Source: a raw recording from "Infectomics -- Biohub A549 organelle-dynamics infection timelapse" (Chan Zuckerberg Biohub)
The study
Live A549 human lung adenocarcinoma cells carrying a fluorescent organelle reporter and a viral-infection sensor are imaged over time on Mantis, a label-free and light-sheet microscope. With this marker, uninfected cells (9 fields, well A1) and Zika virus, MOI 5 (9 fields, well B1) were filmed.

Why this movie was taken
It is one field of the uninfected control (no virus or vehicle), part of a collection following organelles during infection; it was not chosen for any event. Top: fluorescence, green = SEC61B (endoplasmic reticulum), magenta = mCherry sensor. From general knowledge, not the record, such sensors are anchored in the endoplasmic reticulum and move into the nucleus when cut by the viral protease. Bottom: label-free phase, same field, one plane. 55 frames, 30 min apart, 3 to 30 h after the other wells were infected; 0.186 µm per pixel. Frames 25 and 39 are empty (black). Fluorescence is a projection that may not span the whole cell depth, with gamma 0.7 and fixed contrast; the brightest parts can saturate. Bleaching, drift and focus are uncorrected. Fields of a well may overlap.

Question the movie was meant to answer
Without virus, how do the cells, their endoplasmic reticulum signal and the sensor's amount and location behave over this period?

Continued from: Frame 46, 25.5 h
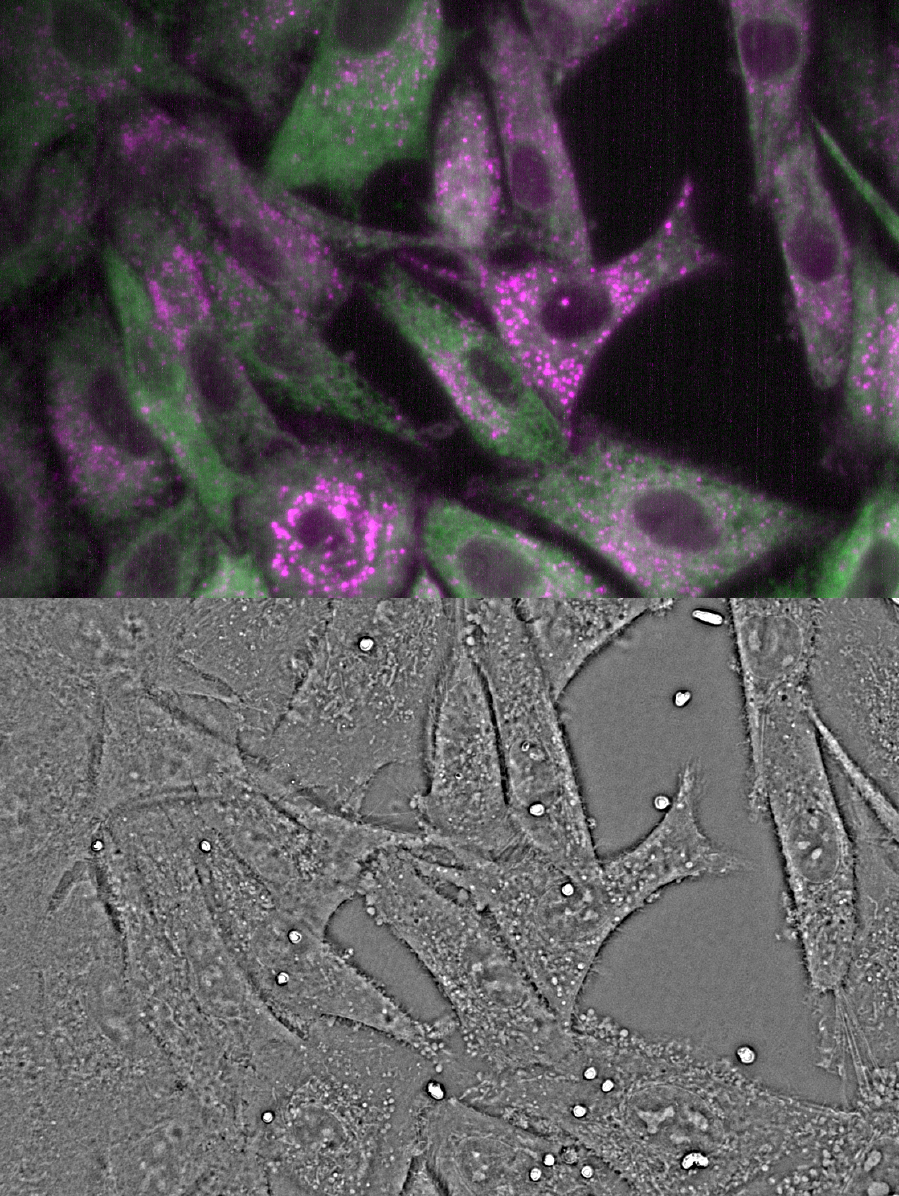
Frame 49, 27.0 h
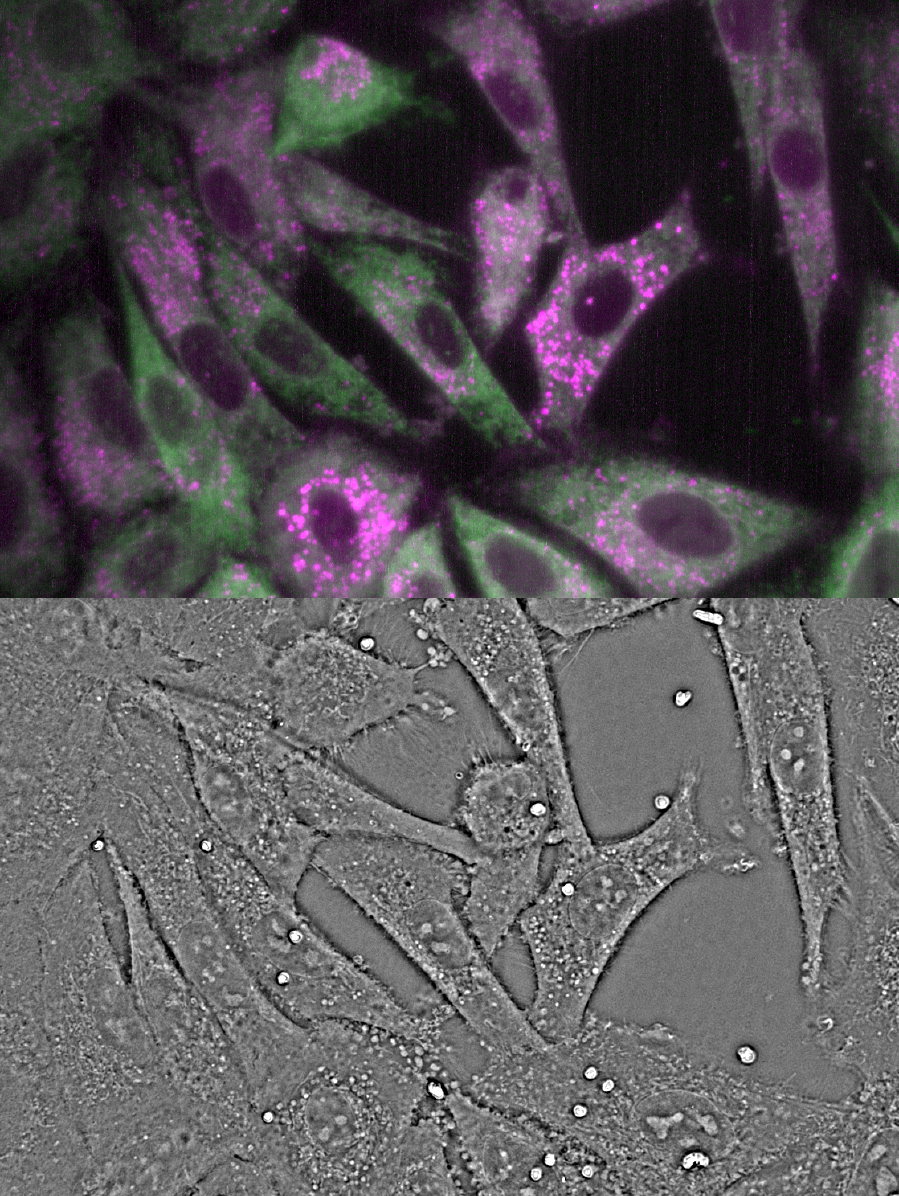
The upper bright cell has let go of much of its attachment, and one of the neighbours is filling the gap beside the small cell. The bright cell narrowed by 26.0 h, then pulled to the field edge as a rounded body by 26.5 h, leaving a broad fan of retraction fibres. At 27.0 h a smaller SEC61B-bright cell with clustered sensor puncta is spreading there. It is probably a daughter, but cleavage was not seen, so retraction and re-spreading remain possible.

The cell that advanced at 25.5 h pulled in its rear by 26.0 h, then extended its lower end between the elongated cell's daughter and the small cell. Its body is still tall, with a small nucleus at the rear. The small cell's facing edge has drawn away.

The small cell's sensor spot has followed its nucleus as it moved and tilted, strengthening a nuclear or envelope association. Several nuclei look sharper, probably through focus or flattening, without clear diffuse sensor gain.

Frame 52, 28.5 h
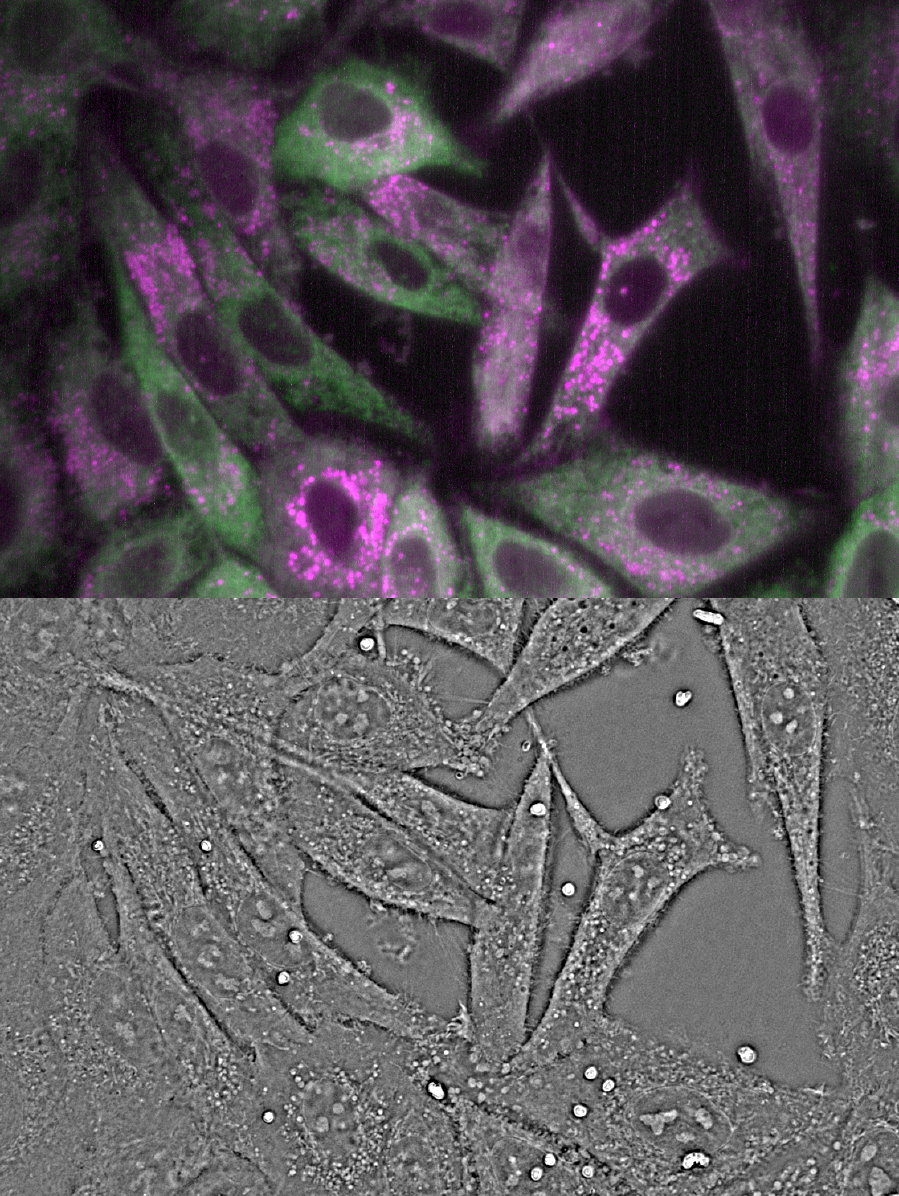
The cell that had pushed down beside the small cell has now claimed that space, and its neighbours are giving way. Its leading end advanced at each time point until it reached the cells below, and by 28.5 h the body is a long spindle with SEC61B throughout. The elongated cell's daughter still held its tail at 27.5 h, then pulled it in by 28.0 h and shortened. Contact with the newcomer may have triggered that release, but ordinary rear detachment would look similar.

The small cell's lower lobe stayed broad until 28.0 h, then narrowed. A thin strand now rises from its top where the withdrawing upper spindle had been attached, probably drawn out by tension.

The upper bright cell has flattened, revealing one nucleus with several nucleoli and sensor puncta packed to one side. Daughters elsewhere in this sheet were also re-spreading within about an hour of rounding, with puncta clustered beside a growing nucleus, so division with the sister out of view remains likely. Cleavage was not seen, so retraction and re-spreading is still possible.

The small cell's sensor spot persists over its nucleus, dimmer at 27.5 and 28.0 h and bright again at 28.5 h, as if it shifts in depth. Diffuse nuclear haze has not clearly risen in any cell.

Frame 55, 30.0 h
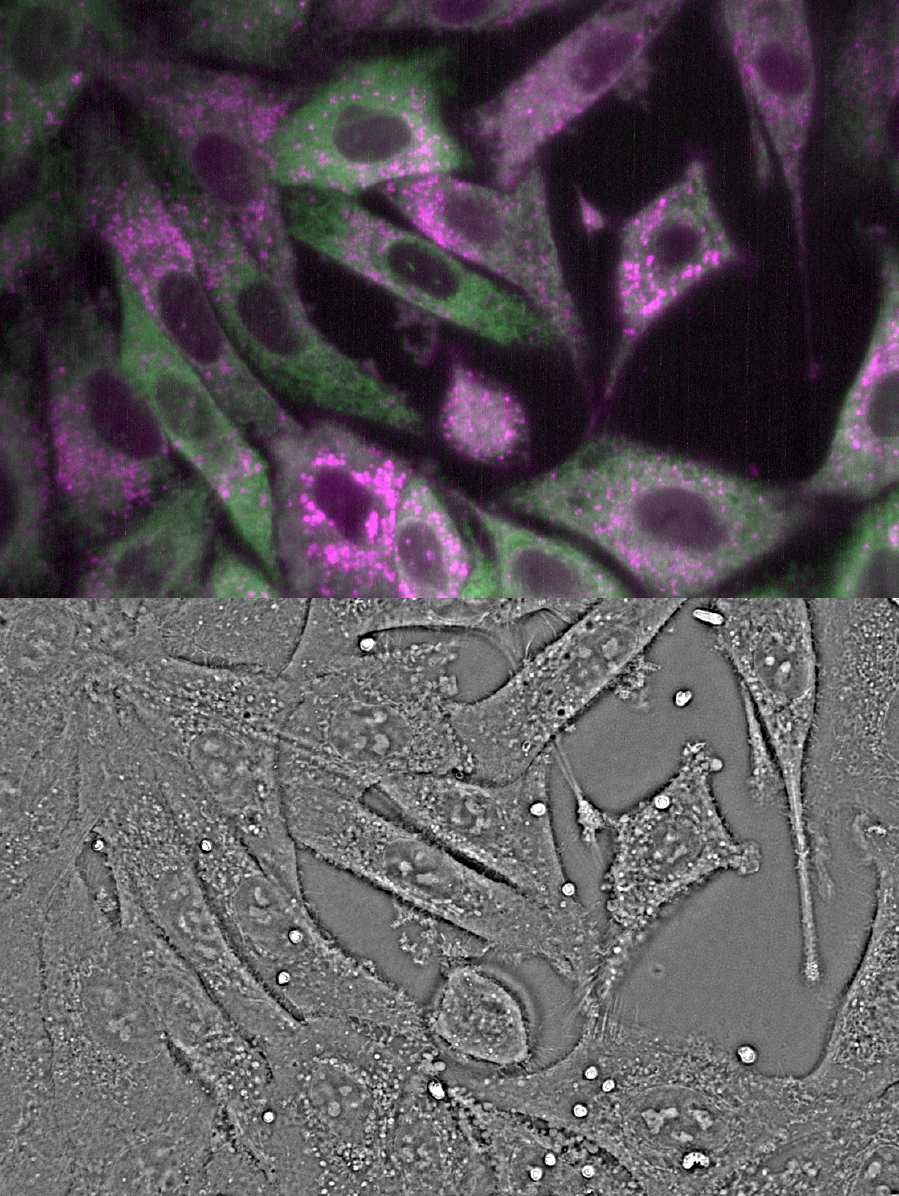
The cell that claimed the space beside the small cell has let go of it and rounded up. Its upper end withdrew by 29.0 h, and it was a compact ball by 29.5 h and remained so at 30.0 h, with SEC61B and sensor puncta packed throughout. The same cell had drawn into a rounded body at 26.0 h and re-extended without dividing, its nucleus visible at 27.0 h, so adhesion loss is at least as likely as mitotic rounding; no chromosomes or cleavage are visible now. A neighbouring cell extended a tapered, SEC61B-containing front into the vacated space, and the upper spindle reversed, spreading a broad end back toward the group.

The small cell, still undivided, has retracted its lower lobe into a fine tail and gathered its sensor bodies around the nucleus. Its side strand has become an isolated-looking piece of cytoplasm, perhaps still joined by a thin thread.

Its nuclear sensor spot was bright at 29.0 h, faint at 29.5 h and is not distinct at 30.0 h. The nucleus is shrinking in outline as the cell contracts, so tilt or focus may hide it. To the end of this movie, the uninfected cells keep a continuous ER and mostly punctate, cytoplasmic sensor, with weak nuclear haze but no clear gain.

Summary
Uninfected A549 cells reshape by gaining and losing adhesions, probably through actin-driven protrusion and myosin-driven retraction, while the ER extends into the new processes. From 3 to 12 h, most movement was probing: the small cell repeatedly made and lost contacts with its neighbours, and the central nucleus turned by 11 h. A spindle-shaped cell rounded and divided between 12.5 and 13.5 h. A burst of divisions followed: the right-hand cell by 17 h, the far-left cell by 18 h, the left bright cell by 18.5 h, the upright cell by 19 h, the elongated cell by 19.5 h and the central cell by 21.5 h. Daughters inherited ER and sensor puncta, flattened and dispersed by 24 h, leaving a more crowded sheet. Later, the upper bright cell probably divided around 26.5 h, and cells competed for space beside the small cell; one rounded up at 29.5 h, with its fate unseen. The small cell showed no division. Apparent ER contraction at 7 and 11 h was a focus effect: phase showed the cell still spread, and the signal fell at about the same times in other fields.

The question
Location is clear. Without virus, cells migrate and divide, SEC61B stays continuous through interphase cytoplasm, and the sensor remains mainly in cytoplasmic puncta. Typical nuclear sensor signal stayed near 0.4 to 0.7 of the surrounding cytoplasm, with no net rise, even after mitosis. In two Zika fields the same measure passed 1 by about 11 h and reached about 5 by 28.5 h, so the test detects sensor release when it happens. A related reporter began entering nuclei about 8 h after dengue infection (PMC9640912).

Amount does change. Between 3 and 30 h, field-average SEC61B fell by about a quarter and sensor rose by nearly half, with a focus-related dip in both between. The sensor-to-SEC61B ratio doubled, from about 0.65 to 1.3, and doubled similarly in three other control fields. It also rose in the infected fields, so a changing ratio is not itself a sign of infection. Crowding cannot readily explain a ratio; stronger SEC61B bleaching, changing expression or sensor accumulation could. Mitotic ER is unresolved, and fields of one well are not independent.

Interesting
First, six divisions fell within about 17 to 21.5 h. Three other control fields, sampled coarsely, showed divisions scattered from about 3.5 to 27 h, so local chance or shared ancestry of neighbours is likelier than synchrony across the well (moderate confidence). Mitotic counts across all control fields, with a cell-cycle reporter, would test it.

Second, sensor body size differs persistently between cells. The small cell kept coarse bodies and did not divide for 27 h, but the lower bright cell, with finer puncta, did not divide either, so any link between sensor load and slow cycling is weak. LAMP1 labelling, lysosome inhibition and lineage tracking would test it.

Third, a sensor spot stayed over the small cell's nucleus from about 5 h to 29 h, on the same side of its centre, faint at first and several times brighter from 24.5 h. It carried little SEC61B, which argues against a simple envelope fold; an intranuclear body or a lysosome held in a nuclear pocket fits better (moderate to high confidence in nuclear association, low in identity). Confocal stacks with lamin and LAMP1 markers would distinguish these.

